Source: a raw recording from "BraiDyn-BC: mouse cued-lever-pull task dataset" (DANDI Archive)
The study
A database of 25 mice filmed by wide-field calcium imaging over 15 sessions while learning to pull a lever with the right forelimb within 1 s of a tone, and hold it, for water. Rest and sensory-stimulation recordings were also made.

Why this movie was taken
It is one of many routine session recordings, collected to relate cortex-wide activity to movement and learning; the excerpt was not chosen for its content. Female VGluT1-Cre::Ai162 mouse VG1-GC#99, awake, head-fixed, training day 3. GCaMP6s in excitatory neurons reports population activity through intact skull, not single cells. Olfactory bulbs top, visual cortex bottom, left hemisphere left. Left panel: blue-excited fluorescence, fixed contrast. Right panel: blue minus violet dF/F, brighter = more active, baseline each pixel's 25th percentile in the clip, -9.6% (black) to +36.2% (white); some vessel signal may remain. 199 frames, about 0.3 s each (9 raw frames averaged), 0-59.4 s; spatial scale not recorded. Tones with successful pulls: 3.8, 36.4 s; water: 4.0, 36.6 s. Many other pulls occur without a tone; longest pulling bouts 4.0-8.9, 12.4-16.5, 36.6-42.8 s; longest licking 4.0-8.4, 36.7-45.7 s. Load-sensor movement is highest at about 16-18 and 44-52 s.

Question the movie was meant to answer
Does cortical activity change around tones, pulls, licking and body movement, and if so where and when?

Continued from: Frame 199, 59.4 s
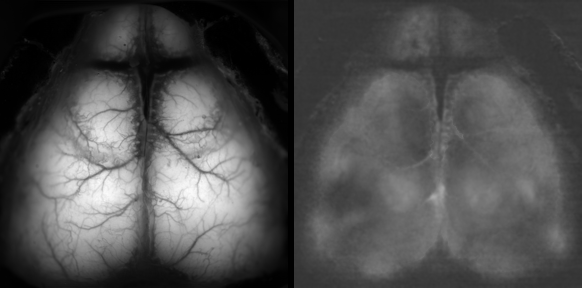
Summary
Excitatory neurons in the mouse's dorsal cortex share thalamic, callosal and corticocortical input, so groups of regions switch on and off together; GCaMP6s reports this as smoothed population calcium. The cortex moved between a few recurring states. An anterior, anterolateral and limb-trunk sensorimotor pattern accompanied pulls made with licking, rewarded (4.5-8.4, 36.9-42 s) or uncued (12.6-15.3 s, and short ones near 19, 22, 25, 28, 32, 53 and 55.5 s). A medial frontal and probable barrel pattern appeared strongly at 3.3 s, clearly at 31.2-31.8 s and weakly at 12.0, 27 and 35.4-36.3 s. Limb-trunk, then visual cortex dominated strong body movement (16-18, 44-52 s). Bilateral quieting separated many episodes (3.0, 11.7, 18.3, 26.4, 33.9, 52.5 and 54.9 s). Anterior cortex sometimes led limb-trunk cortex (24.3-25.5, 27.6-28.8, 55.2-56.1 s), but not always. Many states were near-symmetric, but right limb-trunk cortex exceeded left in both rewarded bouts, and 56.7-57.6 s was clearly left-biased. The olfactory bulbs followed a partly separate course.

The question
The movie answers it partly. Cortical activity clearly changes around rewarded events, first in anterior and lateral sensorimotor cortex (4.5, 36.9 s), then in limb-trunk cortex. The same pattern with uncued pulls shows that neither a tone nor water is needed. It outlasts licking at 13.3-15.3 s, whereas pulls without licks during strong movement (46.1, 47.8, 49.8 s) did not recruit anterior frontal cortex strongly. Across 2 s bins, limb-trunk activity followed body movement closely (correlation about 0.9), while anterior frontal activity hardly did (about 0.25). Tone, pull, water and licking nearly coincide in only two trials, so their contributions cannot be separated, and some medial frontal activity preceded both tones (3.3, 36.0-36.3 s). The midline sinus flashed within about half a second of all 12 licking onsets, so blood signal inflates those frames, with little measurable tissue shift. Learning cannot be judged from one clip.

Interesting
First, the medial frontal pattern arose within about a second before five of the 15 pull bouts that began in the clip, two rewarded and three uncued, when body movement was low; other pulls lacked it. This could reflect movement preparation or whisking, since whisker-pad stimulation in this mouse lights the same two areas. Whisker video, averaging across many trials, and silencing medial frontal cortex would test it.

Second, the olfactory bulbs tend to lag cortex and separate from it: they are below baseline during the 31.8 s burst, yet active at 52.5 s while most of cortex is quiet, and they follow body movement over seconds. Sniffing could drive them. I am confident of the dissociation, less so of its cause, since blood signal may differ there; respiration recording and nasal-airflow manipulation would help.

Third, visual cortex outlasts sensorimotor cortex when strong movement ends (18.3, 52.5 s). Lingering arousal or visual input could sustain it, with incomplete blood correction an alternative. I am moderately sure of the pattern; pupil tracking, recording in darkness, and a calcium-insensitive fluorophore control would separate these.

